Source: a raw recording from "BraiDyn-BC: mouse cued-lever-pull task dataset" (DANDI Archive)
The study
Wide-field calcium imaging of the dorsal cortex was combined with behavioural measurements while 25 water-restricted, head-fixed mice trained over 15 sessions to pull a lever with the right forelimb within 1 s of a tone and hold it for water.

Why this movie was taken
It is one of many recordings collected to relate cortex-wide activity to movement and learning; this excerpt was not chosen for its content and may be uneventful. Male VGluT1-Cre::Ai162 mouse VG1-GC#85, awake, training day 7. GCaMP6s in excitatory neurons reports population calcium, not single cells, through the intact skull. Left: blue-excited fluorescence, fixed contrast. Right: blue minus violet dF/F, -7.9% (black) to +39.9% (white), relative to each pixel's 25th percentile; some blood-flow signal may remain on vessels. Olfactory bulbs top, visual cortex bottom, left hemisphere left. Clip 0 to 59.4 s, 199 frames, 9 raw frames averaged each (about 0.3 s). Scale not recorded. Tones (0.2 s): 3.8, 8.6, 13.1, 21.4, 25.3, 30.1, 37.5, 47.0, 51.5 s; water: 47.4, 52.3 s (the 47.0 s tone is nevertheless listed as missed). Lever, licks and body movement were logged separately.

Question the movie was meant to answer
Does cortical activity change around tones, lever pulls, licking, water and body movement, and if so where and when?

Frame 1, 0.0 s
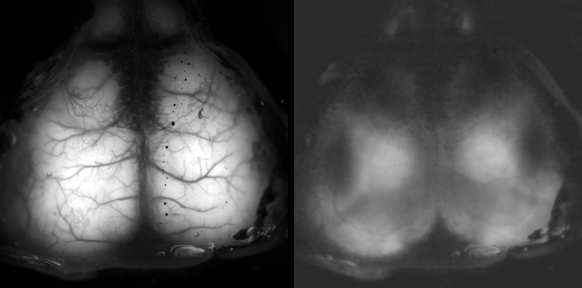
The dorsal cortex of an awake, head-fixed mouse is seen through the intact skull, with frontal motor areas behind the olfactory bulbs, somatosensory cortex in the middle and visual cortex at the back. Excitatory neurons carry GCaMP6s; when they fire, calcium enters, the sensor brightens, and each point sums many cell bodies and their neuropil. Because GCaMP6s decays over hundreds of milliseconds or more, a frame also carries recent activity. Thalamic input, long-range cortical connections and arousal shape these patterns, and callosal links help the hemispheres act together. The experiment asks how this network responds to a tone, a right-forelimb pull (expected to engage left motor cortex most), licking and water.

The cortex is already active before the first tone. Calcium is well above each area's own low reference in paired central patches, probably limb and trunk somatosensory cortex, and in posterior, probably visual, cortex. Frontal cortex and a lateral strip beside each patch lie much nearer reference. This near-symmetry suggests a shared bilateral state, perhaps from spontaneous movement, posture or arousal, but one frame cannot separate these. Pial vessels stay largely absent from the corrected map, so haemodynamics alone probably do not explain the patches.

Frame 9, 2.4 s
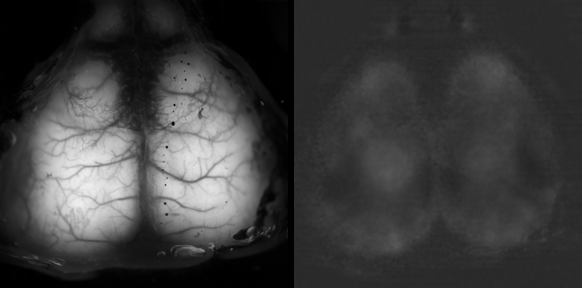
The bout of activity in somatosensory and visual cortex ends before any tone, and it ends as the mouse stops moving. A lever pull is logged at 0.1 to 0.5 s, and body movement falls from above the session average in the first two seconds to well below it afterwards. Both central patches stay strongly active until about 1.2 s, while visual cortex is already fading. All of these areas then fall, reaching near their own low reference by 2.4 s, with slightly more calcium left in the left patch. A fall over roughly a second fits population firing dropping sharply while GCaMP6s unbinds calcium more slowly. The near-simultaneous decline across both hemispheres supports a shared drive being withdrawn, probably movement feedback or the arousal that goes with it.

Frontal cortex does the opposite: anterior, probably motor, areas rise modestly on both sides around 2.1 s and are now as active as the fading central patches, or more so. That rules out a uniform dimming across the cortex. It could reflect small orofacial or limb movements or spontaneous frontal activity, but the frames cannot tell these apart.

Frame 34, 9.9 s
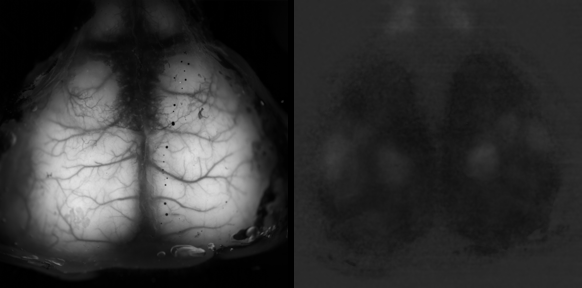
The cortex goes through two short bilateral bouts, each running from frontal to somatosensory areas. In both, the frontal phase starts before the tone and the somatosensory phase coincides with a lever pull. By 3.6 s frontal, probably motor, cortex is strongly active along with midline and posterior areas, while somatosensory cortex stays low. The 3.8 s tone comes too late to explain this, so spontaneous movement, arousal or anticipation is more likely. From 4.2 to 4.8 s activity moves to the paired central patches and the cortex lateral to them, probably limb and orofacial somatosensory areas. Pulls are logged at 4.1 and 4.5 s with licks between, so movement feedback is a good explanation. By 6.0 s the cortex has dropped below reference, either true quiet or residual blood-flow signal.

The right central patch reactivates by 7.5 s and frontal cortex is strong on both sides by 8.1 s, so this bout too begins before its tone, at 8.6 s. Somatosensory cortex peaks at 9.0 to 9.3 s, around a pull and lick at 9.1 s, and by 9.9 s only weak remnants persist there. The pulls are too short to earn water. They are made with the right forelimb, yet both hemispheres rise almost equally, so symmetry cannot rule out a one-limb pull.

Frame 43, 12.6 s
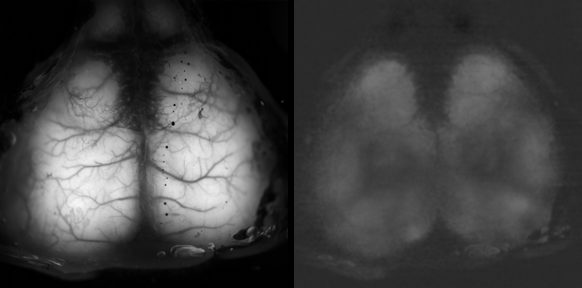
The cortex falls into its deepest bilateral low so far and then builds a new bout with no tone, lever pull or lick logged, so this activation is internally driven or goes with a movement the sensors do not register. By 10.2 s nearly all of it has fallen below reference, with the somatosensory patches fading last, and the low bottoms at 10.5 s, about 7% below reference on average. This probably reflects reduced firing, although delayed blood-volume change after the previous bout could deepen it.

Anterolateral frontal, probably secondary motor, cortex rises first, clearly by 11.1 s. Lateral cortex, perhaps whisker and orofacial somatosensory, and then visual cortex strengthen by 12.0 s. Spread over about a second is too slow for simple axonal conduction, suggesting successive recruitment, perhaps by whisking, facial movement or rising arousal. The central limb and trunk patches instead stay well below reference at 11.7 s while their neighbours rise, as local inhibition or lost thalamic drive might produce. By 12.6 s they are partly recovered but still weakest, so this bout has a different regional make-up from the earlier ones. The cortex is already active before the 13.1 s tone.

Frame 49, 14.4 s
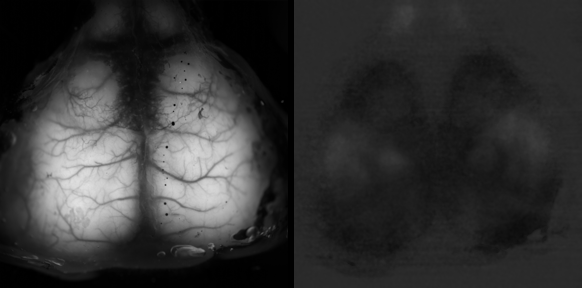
The bout passes from frontal and visual cortex to somatosensory cortex and then collapses, repeating the front-to-somatosensory order seen around the 3.8 s tone. Anterolateral frontal cortex is highest at 12.0 to 12.3 s. Medial frontal, retrosplenial and visual areas peak together at 12.9 s, about when the 13.1 s tone sounds, but they had been rising for a second or more. The paired central patches, until now the least active, take over by 13.5 s and peak with adjoining lateral somatosensory cortex by 13.8 s. A single lick contact is logged at 13.4 s and no lever pull, so mouth movement could add to this late phase. The handover to somatosensory cortex therefore does not need a pull, and the left patch was already recovering at 12.9 s.

By 14.4 s most cortex is below reference, with only somatosensory remnants. The rapid, widespread fall suggests shared drive was lost, though delayed blood-volume change may deepen it. The olfactory bulbs, especially the left, rise weakly as cortex falls, perhaps through sniffing or residual blood-flow signal.

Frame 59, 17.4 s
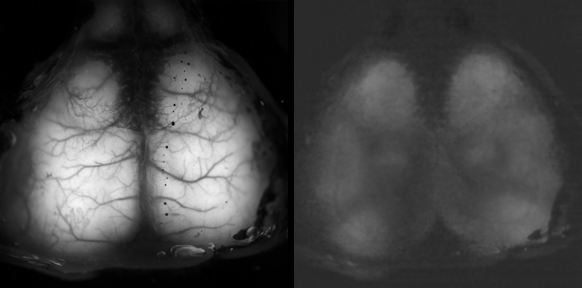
The cortex drops into another deep low, almost as deep as the one near 10.5 s, and then starts another bout with no tone since 13.1 s, so internal drive or movement is the likely cause. At 15.0 s nearly all areas lie well below reference on both sides. Firing has probably fallen together, though blood volume lagging the last bout could exaggerate the depth.

Recovery starts along the midline. By 15.9 s posteromedial, probably retrosplenial, cortex leads, while anterolateral frontal cortex and the central patches remain low. This differs from the frontal-led start of the previous bout; in other work, retrosplenial and medial frontal areas form a connected midline network. Frontal, probably secondary motor, cortex dominates by 16.5 s. At 16.8 s the midline dips as the limb and trunk patches emerge, so the drive is not uniform. By 17.4 s activity is broad, with visual cortex rising and frontal cortex easing. An uncued lever pull is logged at 17.5 s, about a second after frontal cortex became dominant, so the bout precedes the pull and could help launch it. The olfactory bulbs fade as cortex recovers, again opposite to it, which sniffing or residual blood-flow signal could explain.

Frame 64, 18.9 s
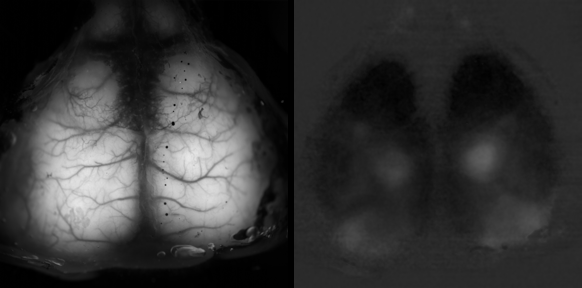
The bout moves from frontal to somatosensory and visual cortex and then collapses, this time with no tone for over four seconds but just after an uncued lever pull at 17.5 s, so the cue is not needed for this sequence. Frontal, probably motor, cortex is already fading at 17.7 s as visual cortex and the central limb and trunk patches strengthen. By 18.0 to 18.3 s somatosensory activity forms a band from each patch forward and laterally, while a more lateral spot, perhaps barrel cortex, stays weaker. Feedback from the pull and the body movement around it could produce this pattern; strong whisker input seems less likely.

Frontal cortex falls from near reference at 18.3 s to far below it by 18.9 s. Firing has probably dropped, with lagging blood volume perhaps adding depth. The central patches outlast it, the right more strongly. The pull was made with the right forelimb, so this right bias is not a simple contralateral limb signal; left-body or postural input, or slower decay there, could explain it. The olfactory bulbs peak near 18.3 s, before the frontal low, so they are not simply its mirror image.

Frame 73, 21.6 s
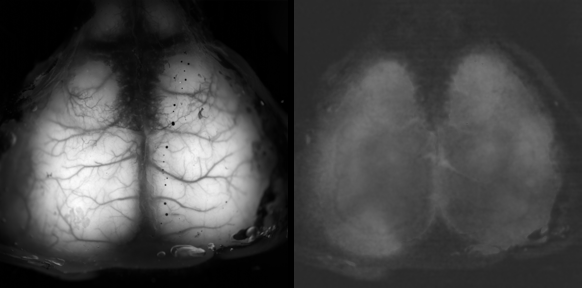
The cortex sinks through another bilateral low and rebuilds from the front, again before the tone. By 19.2 s only the right limb and trunk patch is clearly active, its left counterpart already near reference, and by 19.8 s both have faded while frontal cortex is climbing out of its low.

Anterolateral frontal, probably secondary motor, cortex is clearly active by 20.1 s. The active zone then extends medially and into lateral, perhaps orofacial, cortex by 21.0 s, while central and posterior areas lag. Whisking or arousal could recruit areas in this order; no lick or pull is logged during the build-up. The 21.4 s tone therefore cannot have started the spread, though it may have boosted it, and a short pull follows at once, at 21.5 s.

By 21.6 s activity is broad, with frontal cortex easing and visual cortex strongest on the left. The midline sinus and a joining vein now stand out, as the pull is made. The surface vessels do not shift sideways, so a brief change in venous blood, or in depth or pressure, is likelier than sideways brain motion. Midline signal here is not good evidence of retrosplenial firing.

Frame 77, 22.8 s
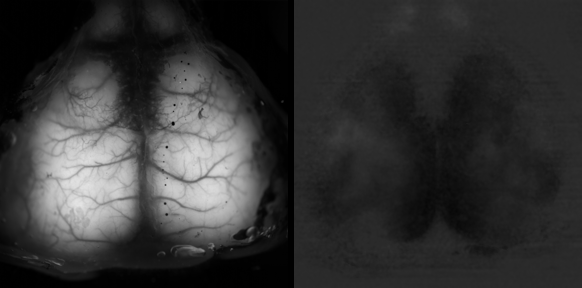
The bout passes into somatosensory and visual cortex and then collapses, the same ending as in the earlier cycles. By 21.9 s the central limb and trunk patches and adjoining lateral somatosensory cortex have strengthened, and visual cortex is strong on both sides as frontal cortex eases. This peak comes about half a second after both the 21.4 s tone and the short pull at 21.5 s. The 17 to 18 s bout peaked equally soon after a pull that had no tone, so the pull or its body movement fits this phase better than the cue does. The rise is again nearly equal in the two patches, although only the right forelimb works the lever. The pull is too short to earn water.

Medial frontal and midline cortex fall first, by 22.2 s, while somatosensory and visual areas hold on. Between 22.2 and 22.8 s these drop too, leaving weak somatosensory remnants and the deepest low along both medial edges. Shared drive has probably been withdrawn, with blood-volume effects perhaps adding depth. The olfactory bulbs again rise weakly as the cortex falls.

The midline vessel signal fades within about 0.6 s, so it belongs to the moment of the pull, not to the bout.

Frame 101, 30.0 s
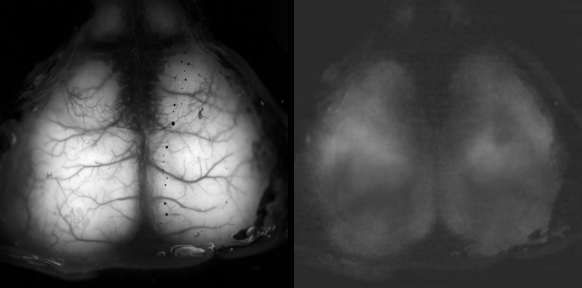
The cortex alternates between widespread quiet and bilateral activation twice more, continuing bouts that have recurred about every 4.2 s since about 13 s. The tones are less regular and only some bouts contain a pull, so this spacing favours a slow internal rhythm, perhaps of arousal, that movements can ride on. In other mice, self-initiated pulls fell at particular phases of slow limb-cortex oscillations (PMC9671502).

Each low moves backward. Anterolateral frontal cortex is lowest near 24.0 s and again near 27.3 s; by 25.2 and 28.8 s it has recovered while central and posterior areas stay low. Visual cortex falls to the bottom of the display range at 25.2 s, probably through reduced firing plus lagging blood volume.

Paired medial frontal and lateral, perhaps orofacial or barrel, spots stand out at 25.2 s, barely above reference, around the 25.3 s tone. Somatosensory cortex peaks at 26.1 s, and visual cortex and the olfactory bulbs are highest at 26.4 to 26.7 s as it fades. The next bout is already broad at 29.7 s, before the 30.1 s tone. Anterolateral somatosensory cortex is stronger on the left in both bouts, although the mouse makes no pull to the 25.3 s tone, so this left bias does not mark a pull.

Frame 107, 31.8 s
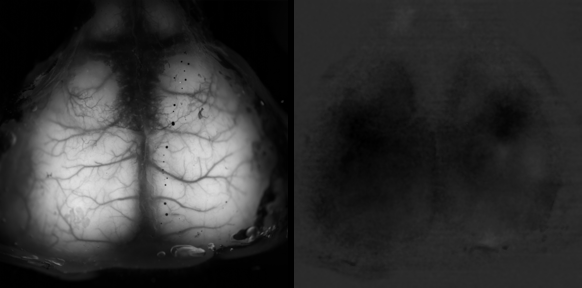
The bout ends region by region, and the hemispheric balance tips from left to right as it goes. Somatosensory cortex peaks at 30.0 to 30.3 s, its anterolateral part still stronger on the left. A short pull is logged at 30.1 s, with the tone, but the areas were already active, so the tone and pull could at most have boosted them.

By 30.6 s paired medial frontal areas and a lateral spot on each side, perhaps barrel cortex, fall first and deepen to 31.2 s. Visual cortex strengthens meanwhile, most on the right at 30.6 to 30.9 s, so drive is being redistributed before it is lost. The lateral spots quieten beside active neighbours, as local inhibition or reduced whisker input might produce.

A small right somatosensory focus outlasts its left counterpart, which could reflect left-body input; the brief right-forelimb pull leaves no lasting left signal. Left cortex falls faster after 31.2 s, and by 31.8 s nearly everything is below reference, with blood volume perhaps adding depth. The olfactory bulbs again rise as cortex declines, then fade.

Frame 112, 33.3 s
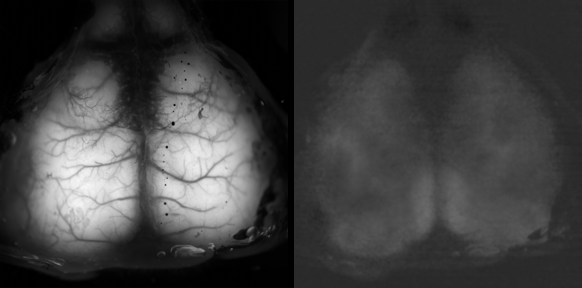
The cortex sits in a low for about a second, then switches on across both hemispheres within roughly 0.6 s. No tone has sounded since 30.1 s, so an internal drive such as rising arousal, or an uncued movement, is the likely trigger. The low deepens in the central limb and trunk patches and moves into lateral visual cortex, darkest at 32.4 to 32.7 s, while medial posterior cortex begins to recover.

At 33.0 s frontal, probably motor, cortex, a lateral area perhaps including barrel cortex, and posteromedial cortex rise together. The central patches lag until 33.3 s. A rise this abrupt and symmetric favours synchronous firing over slower blood-flow change.

By 33.3 s paired strips beside the midline, probably retrosplenial cortex, are strongest. The sinus between them stays low, so this is better evidence of midline cortical activity than the vessel signal at 21.6 s. The olfactory bulbs dip below reference, again opposite to cortex.

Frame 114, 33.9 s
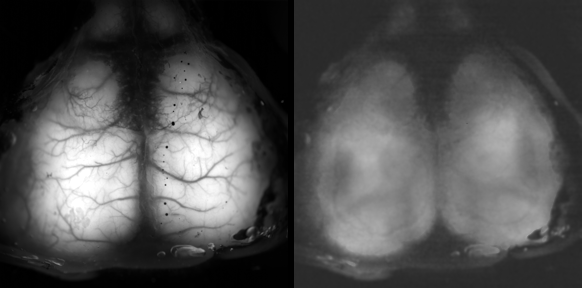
The cortex escalates from a midline-led start into strong bilateral activation, and somatosensory and visual areas take over. An uncued lever pull is logged at 33.7 to 33.9 s, with no tone since 30.1 s. The rise began about 0.7 s before the pull, so internal drive or preparation started it and the movement probably added to it. By 33.6 s calcium is up almost everywhere, with the retrosplenial strips still standing out. By 33.9 s frontal, probably motor, cortex has levelled off, while the central limb and trunk patches, adjoining anterior somatosensory cortex and visual cortex keep climbing and swallow the midline lead. Feedback from the pull and body movement could add this later phase to a broad arousal drive.

A lateral spot on each side, perhaps barrel cortex, lags its neighbours although nearby cortex was among the first to rise. Weaker whisker input or local inhibition could explain this. Both hemispheres rise almost equally although only the right forelimb works the lever. The olfactory bulbs now rise with cortex, but tissue beyond the cortical edge also brightens slightly, so scattered light or motion may contribute there.

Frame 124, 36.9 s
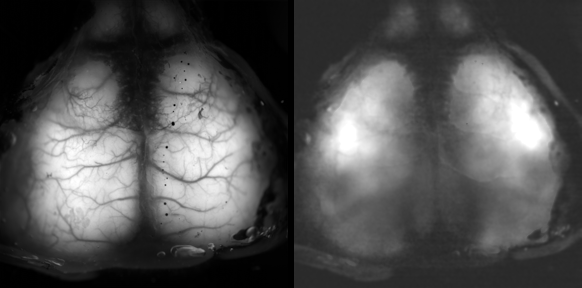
The cortex does not collapse into another shared low this time. It hands activity over, without a tone, to one strongly driven bilateral network while the mouse starts moving: body movement rises from under half the session average to nearly twice it from 34 s. Until 34.8 s the limb and trunk patches and visual cortex keep climbing while frontal cortex stays level and the lateral, perhaps barrel, spots lag. By 35.4 s left anterior somatosensory cortex forms a strong focus. By 36.0 s both sides have anterolateral foci, and retrosplenial and medial posterior areas are fading.

By 36.9 s both foci reach the top of the display range, about 40% above reference, the right one larger, and frontal cortex has risen with them. No lick or lever contact is logged from 34 s on, so licking at the spout or pulling cannot explain this. The place, probably mouth and forelimb sensorimotor cortex, would suit chewing, grooming or paw movement off the lever, with motor output and sensory feedback reinforcing each other. Visual cortex falls meanwhile, so general arousal alone is a poor explanation. The 37.5 s tone has not yet sounded. A vein now outlined on the right suggests some residual blood flow, but the foci do not follow vessels. This sustained state interrupts the roughly four-second rhythm.

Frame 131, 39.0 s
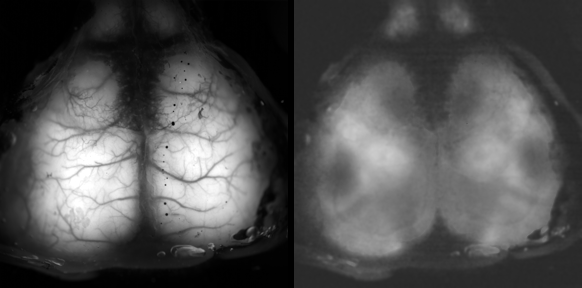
The cortex swaps networks without passing through a quiet phase: the mouth and forelimb sensorimotor foci disengage, and limb and trunk somatosensory cortex takes over as a lever pull begins. Both foci stay near the top of the range to 37.5 s, though the saturated core on the right has shrunk by then, too close to the tone to say whether the cue matters. They then weaken steadily but remain the most active areas until about 38.4 s. This gradual decline fits reduced firing smoothed by slow GCaMP6s decay, perhaps as chewing or grooming gives way to the pull.

The mouse touches the spout at 38.1 s and pulls from 38.5 s, too late for the 37.5 s tone to bring water. Retrosplenial and posterior cortex recover by 38.4 s, and the central patches jump between 38.1 and 38.7 s, the left from 12 to 26%, the right from 10 to 22%. Limb or postural feedback from the pull could drive them. The small left bias would suit the right forelimb, but both sides respond. Nearby lateral, perhaps barrel, spots stay much lower, pointing to weak whisker input or local inhibition. The olfactory bulbs remain active as frontal cortex falls, perhaps through sniffing, though residual blood-flow signal remains possible.

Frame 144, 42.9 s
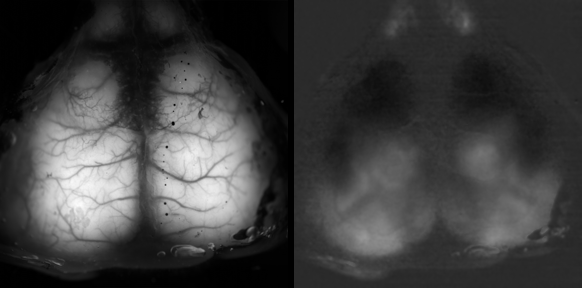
The cortex keeps limb and trunk somatosensory areas active for about three more seconds and then lets them partly fade, with frontal cortex dropping out first. No tone has sounded since 37.5 s, but body movement stays near twice its average to 42 s and the lever is pulled to 39.6 s and again from 40.6 to 41.6 s. Movement and posture, rather than the cue, probably maintain this state.

A second push builds from 40.2 s and peaks at 40.5 to 40.8 s, when frontal, probably motor, cortex and anterior somatosensory cortex strengthen on both sides as the new pull starts. The right lateral, perhaps barrel, spot largely fills in while the left stays lower, possibly through more left-whisker input or released inhibition. By 41.7 s frontal and lateral areas are falling, but the central patches stay strong, as lingering body feedback would allow.

By 42.9 s frontal cortex is below reference and the patches have faded to about a third of their peak but not to quiet, after the pull has ended. Visual cortex persists, so drive is lost from the front first. Lagging blood volume may deepen the frontal low. The olfactory bulbs stay active to 42.3 s, then weaken with the cortex.

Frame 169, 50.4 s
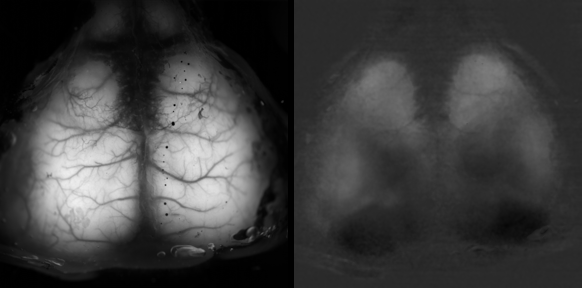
The cortex is re-engaged by a brief pull, loses its broad drive as the mouse becomes still, then shifts activity to frontal and lateral areas around the first water. Somatosensory and visual cortex climb back by 43.5 to 43.8 s, without a tone, around a short pull at 43.4 s and a lick at 43.5 s. By 45.3 s frontal and anterolateral cortex are below reference while posterior areas fade more slowly, again losing drive from the front first. Body movement falls to about a third of average from 46 s, and nearly all cortex is quiet at 46.5 s.

A modest, roughly symmetric rise begins at about 46.8 s and peaks at 47.4 s, near 7% on average, as the 47.0 s tone and the 47.4 s water arrive. Its onset is too close to the tone to assign, and it shows no clear left motor signal. By 48.3 s it has faded. No lick or pull is logged from 44 s to now, so the mouse does not respond to this tone or visibly collect this water.

Frontal, probably motor, cortex then strengthens through 48.9 to 50.4 s with lateral, perhaps orofacial or barrel, cortex. With the body nearly still, whisking, small facial movement or anticipation could drive this. Visual cortex drops below reference, so uniform arousal is unlikely. The olfactory bulbs have gone quiet.

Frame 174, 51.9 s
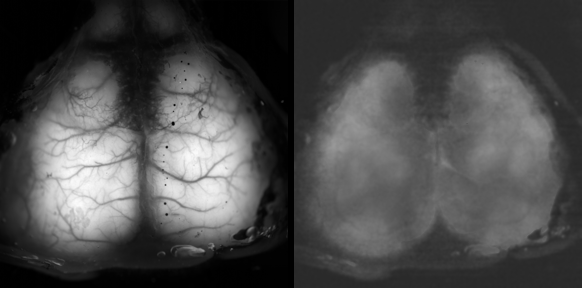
The cortex is already leaving its posterior low before the 51.5 s tone, then activates broadly just after it, as licking starts and before the rewarded pull is logged at 52.2 s. Visual cortex climbs back from below reference by 51.0 s, so that recovery needs no cue. Lateral cortex on both sides, perhaps barrel or orofacial, strengthens by 51.3 s, possibly through whisking or anticipatory mouth movement, then eases slightly.

Between 51.6 and 51.9 s, limb and trunk, anterolateral and visual areas rise together while medial frontal cortex, falling since 51.0 s, stays lower. Lick contacts begin at 51.6 s, before the 52.3 s water, so tongue and jaw movement, tone-evoked arousal and preparation of the pull could all contribute. Both hemispheres respond, and the central somatosensory focus is if anything clearer on the right, so an upcoming right-forelimb pull is not expressed as a simple left motor signal.

The midline sinus and its joining vein stand out again at 51.9 s, as at 21.6 s, both times as the mouse starts to move. The surface vessels do not shift sideways, so a brief venous or depth change is likelier than sideways motion, and the midline rise is weak evidence of firing.

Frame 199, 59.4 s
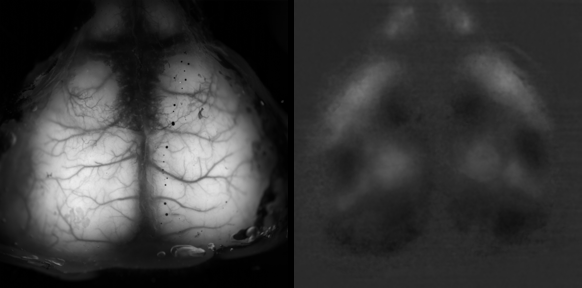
The cortex narrows from broad activation to a limb and trunk somatosensory network and holds it while the mouse holds the lever, from 52.2 to 57.0 s, with body movement reaching about twice average. By 53.1 s both central patches and bands running forward to anterolateral cortex dominate, the right band more strongly. Licking continues to 56.2 s, but the left band fades earlier while the patches stay at 21 to 25%, so licking alone does not maintain them. That is too long for GCaMP6s decay, so firing probably continues, fed by limb and postural feedback. Paired medial frontal areas and lateral, perhaps barrel, spots stay low, arguing against uniform reward arousal. The patches remain equal on the two sides throughout a right-forelimb hold, so they probably report whole-body movement or posture more than the pulling limb.

Without a new tone, anterolateral frontal cortex rises from 57.3 s to a peak at 58.2 s, around short pulls at 57.8 and 58.1 s and a lick at 58.2 s. The right patch fades before the left, and by 59.4 s both are weak as visual cortex falls below reference. Orofacial and limb movement could drive this switch. The olfactory bulbs, up since about 54 s, might reflect sniffing.

The right vein stays outlined to 58.2 s, which lasting blood-flow change during movement could explain.

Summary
Excitatory neurons across dorsal cortex fire in bilateral, shifting networks. GCaMP6s reports their summed calcium, smoothed by its slow decay. Thalamic input, callosal and long-range connections, and arousal probably coordinate them. Limb and trunk somatosensory patches and visual cortex were active at 0.0 s, during a lever pull, and quiet by 2.4 s. Bouts to 23 s began in frontal or midline cortex, passed to somatosensory and often visual cortex about 0.6 s later, then collapsed, with the deepest low at 10.5 s. From about 13 to 30 s they recurred roughly every 4.2 s.

Longer states then accompanied longer movement. Midline-led activation at 33.0 to 33.3 s became broad around a pull. Anterolateral foci, probably mouth and forelimb sensorimotor cortex, peaked near 36.9 s. Limb and trunk areas dominated from 38.7 s, during pulls, and frontal cortex fell before posterior cortex by 45.3 s. Cortex was subdued while the mouse was still, from 46 to 48 s. Broad activation at 51.9 s narrowed to somatosensory patches that lasted through the lever hold.

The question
Yes for body movement, less clearly for the rest. Central limb and trunk patches on both sides followed logged body movement closely (correlation about 0.9 across two-second averages), averaging about 21% above reference in high-movement periods and 3% otherwise. Lever pulls usually fell on or near somatosensory rises (4.1, 9.1, 17.5, 21.5, 30.1, 38.5 s), equal or nearly equal in the two patches although only the right forelimb pulls. Yet similar handovers at 13.5 and 26.1 s had no pull, so pulls do not fully explain them. Most tones fell on activity already under way. The rewarded trial showed a broad rise at 51.6 to 51.9 s as licking began, then patches held at 21 to 25% during the pull. The first water (47.4 s) met a modest symmetric rise and no licks. One clip cannot separate tone, pull, lick and water; that needs trial averages.

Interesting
1. The cortex cycles about every 4.2 s, and several pulls fall in its somatosensory phase. The same mouse, on training day 3, cycled every 3.9 s through a stretch without pulls, so the rhythm may be internal. Self-initiated pulls favour certain phases of slow limb-cortex oscillation (PMC9671502). Confidence in the rhythm is good, in its cause low. Test pull phase over many trials, with pupil and face video.

2. Lateral, perhaps barrel, spots stay low beside active limb and trunk cortex (0.0, 39.0, 54.3 s), and also during movement in this mouse's resting recording. Weak whisker input, local inhibition or residual haemodynamics could explain this. I am confident of the pattern, not the area's identity. Map it by whisker stimulation and track whisking.

3. The olfactory bulbs rise with body movement, here (correlation about 0.8) and in the resting recording (about 0.7), where limb and trunk cortex does not follow movement overall. Sniffing might drive them, but blood flow, motion or scattered light may contribute. Record breathing and compare with a calcium-insensitive fluorophore.

